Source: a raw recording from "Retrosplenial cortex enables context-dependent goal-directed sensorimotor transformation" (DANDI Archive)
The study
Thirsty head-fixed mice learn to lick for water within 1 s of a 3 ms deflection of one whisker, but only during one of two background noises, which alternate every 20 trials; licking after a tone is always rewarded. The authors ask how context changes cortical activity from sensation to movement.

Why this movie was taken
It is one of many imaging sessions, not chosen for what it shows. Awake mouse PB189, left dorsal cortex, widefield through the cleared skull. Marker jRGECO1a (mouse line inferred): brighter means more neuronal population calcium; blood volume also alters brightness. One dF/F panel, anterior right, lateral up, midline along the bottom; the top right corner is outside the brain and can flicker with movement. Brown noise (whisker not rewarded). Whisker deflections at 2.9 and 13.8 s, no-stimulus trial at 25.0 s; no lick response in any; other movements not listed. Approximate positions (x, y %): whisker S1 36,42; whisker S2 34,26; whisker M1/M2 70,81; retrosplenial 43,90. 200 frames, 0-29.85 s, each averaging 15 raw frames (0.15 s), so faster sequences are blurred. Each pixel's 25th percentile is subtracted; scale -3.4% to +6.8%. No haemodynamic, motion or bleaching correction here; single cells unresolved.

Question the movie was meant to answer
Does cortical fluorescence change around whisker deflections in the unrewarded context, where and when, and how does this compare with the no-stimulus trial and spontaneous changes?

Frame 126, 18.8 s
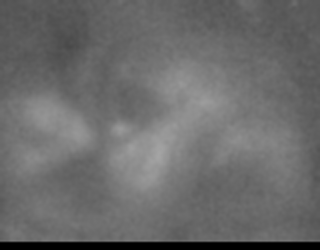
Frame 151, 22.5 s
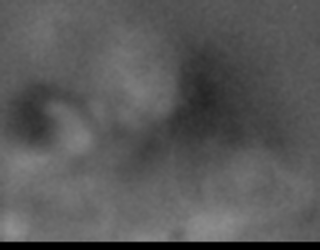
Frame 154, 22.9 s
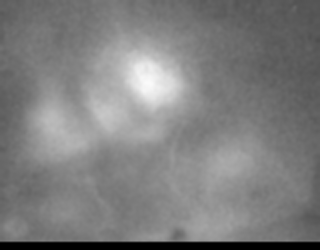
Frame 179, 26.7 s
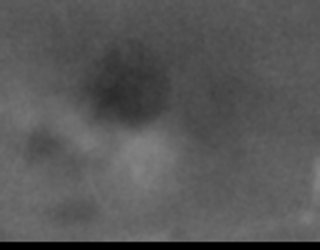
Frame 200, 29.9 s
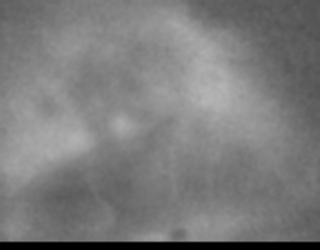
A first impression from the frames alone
A fixed micro-island medial to whisker S1 lights repeatedly at nearly the same place without touch. A compact bright dot appears at 18.8, 24.6 and 29.9 s at practically the same position in the close-ups, and a slightly more medial bright spot appears at 25.5 s. Its surround differs each time: moderate and patchy, mostly low, broadly active, or rising. A travelling wave crest would be unlikely to return to one point in such different states. Inference: it could be a barrel-scale recurrent assembly, a small trunk or posterior parietal (rostrolateral or anterior) node, or the true target barrel, since the whisker S1 coordinates are approximate. If it is the target barrel, the evoked signal has been read slightly off-centre. A gap between vessels that shows tissue signal more clearly could also give a fixed dot.

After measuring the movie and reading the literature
A fixed cortical spot beside the whisker map
In this one awake mouse, a spot of sensory cortex about 0.3-0.5 mm wide lit up briefly at the same place five times in half a minute, and at the matching place in two other recordings of the same animal; it is not the site that answers to the stimulated whisker, and what drives it is untested.

Somatosensory cortex is a map in which each whisker and patch of skin has its own small territory. The first reader saw a tiny bright spot medial to the whisker S1 mark that seemed to return to one place without touch.

What cannot be tested comes first. There is no whisker or face video, sensory map or reflectance channel here, so neither the cause of the spot nor the body part it serves can be established.

The spot is real but the list needs trimming. Two of the four cited moments, 18.6-18.9 and 24.5-24.6 s, share a point to within about one display pixel, with a focus 0.32-0.47 mm wide. The 29.85 s event is 0.13 mm away and follows a moving peak; the 25.5 s event is another focus. Three weaker events, at 6.15, 14.25 and 16.65 s, bring the count to 5, against 0.5 expected. One of the five follows a touch, and the two strongest share a similar limb-area pattern, so "without touch" and "different states" are only partly right.

The stronger test uses the mouse's other two recordings. With registration that excluded the site, 3 and 5 events fall there, against 0.4 and 0.5 expected. This depends on a shift of about 5 px: counts range 1-4 and 2-5 over plausible shifts, and unshifted there is no excess. Two other mice show none, but could not be aligned well.

It is not the target barrel. Only C2 was left untrimmed, and its focus, which rises after 5 of 6 touches, lies 0.65 mm away. Broad brightness does rise at the site after touch. A vessel gap is unlikely: the gain difference could add at most 0.10% against spots of 1-2%, although in the other two sessions the signal correlates modestly with its surround. The baseline subtraction left no fixed spot, and the tdTomato control shows none near the site. Averaging 0.15 s could still hide fast movement within an event.

I tested whether the whole map behaves this way, and that did not hold up. Of 12 repeating foci in this movie, only 2, this one included, repeat in both other recordings. Short clips may explain this, but the claim is therefore kept to one site in one mouse.

The likeliest reading is a column-scale neuronal focus in medial somatosensory cortex, active spontaneously or with unlisted movement. Identity is inferred from position alone. Small, individually reproducible domains in ongoing widefield activity are already known (PMC10174627); what remains is one example seen event by event.

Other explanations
1. Target barrel read off-centre (3%). Against: all whiskers but C2 were trimmed. The C2 focus rises after 5 of 6 PB189 touches (in the sixth it was already up) and lies about 24 px (0.65 mm) from the site. For: unfiltered brightness at the site rises with touch too (0.91 against 1.36% at wS1, and 5.59 against 5.37%), and at 0.15-0.3 s a fine peak appears at (119,130) after one touch. This is read as spread after C2.
2. Vessel gap or static optical window (5%). Against: fine signal does not follow global brightness (r -0.08, 0.17, 0.07); gain at the site ranks 16, 82 and 47% of pixels and would add at most 0.10% against spots of about 1-2%. For: in rec_16214127 and rec_16214131 the site's fine signal correlates 0.34 and 0.33 with its surround, and the rec_16214127 gain map is bright there, as it is at C2.
3. Haemodynamics or movement (4%). Against: brief events, no drift, no such spot in tdTomato. For: no correction or reflectance channel, one control movie of another mouse.
4. Travelling crest pausing by chance (8%). For: frames 198-200 do move. Against: repetition in 3 of 3 PB189 movies.
5. Evoked by touch elsewhere in the trial: 2 of 6 touches are followed by a site event within 0.5 s, base rate 0.19-0.30 per 0.75 s window; cannot tell.
6. Unlisted whisker-stump, face or body movement: compatible with the best explanation, untested.

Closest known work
Nearest: PMC10174627 (opened, passages). Independent components of ongoing widefield calcium data give discrete domains, smaller in primary sensory areas including barrel fields, with maps highly similar within an animal. Same: small recurring domains in spontaneous activity, reproducible in an individual. Different: decomposition of about 20 min recordings rather than single events. Left as new: only that single events at one such place can be seen by eye and set against a target-whisker focus in one mouse.
PMC7026117 (opened, passages): spontaneous barrel and limb sensory motifs; regional.
PMC5328594 (opened, passages): spike-triggered maps of spontaneous activity; regional and long-range.
PMC10015011 (opened, passages): local waves in awake cortex; supports rival 4.
PMC1914403 (not opened, title and opening only): evoked columnar microarchitecture by two-photon imaging.

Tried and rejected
General fixed mosaic across sessions: tested and not supported, 2 of 12 foci repeat in both other movies. Within each movie events do cluster beyond jitter (201, 148, 74 pairs within 3 px against 78, 36, 40). Unregistered comparison: no recurrence; registration excluding the site restored it, with four sub-regions disagreeing by up to 3-4 px in y (3-5 and 4-7 px). The midline mark was too inconsistent to settle it. A phase correlation on the lower vessels alone gave almost no shift, against about 4-5 px for the wider window; the lower vessels run nearly vertically, so they constrain y poorly. Target barrel and static gap rejected. Touch-locking: cannot tell. rec_16214131 is a spliced laser session with licks, and the times a check printed for it use the wrong frame interval (frames are 0.1 s). No direct match for single-column spontaneous events in searches.
AVERAGING OR EXCERPTING: 15-frame averaging (0.15 s) can merge a moving peak into a standing spot or hide its origin; 2x enlargement and smoothing make fits look sharper than the data; widefield light mixes depths and scatters, so true width and single-column origin are unproven. None of these would by itself return a spot to one place. The 30 s and 20 s excerpts limit every count.

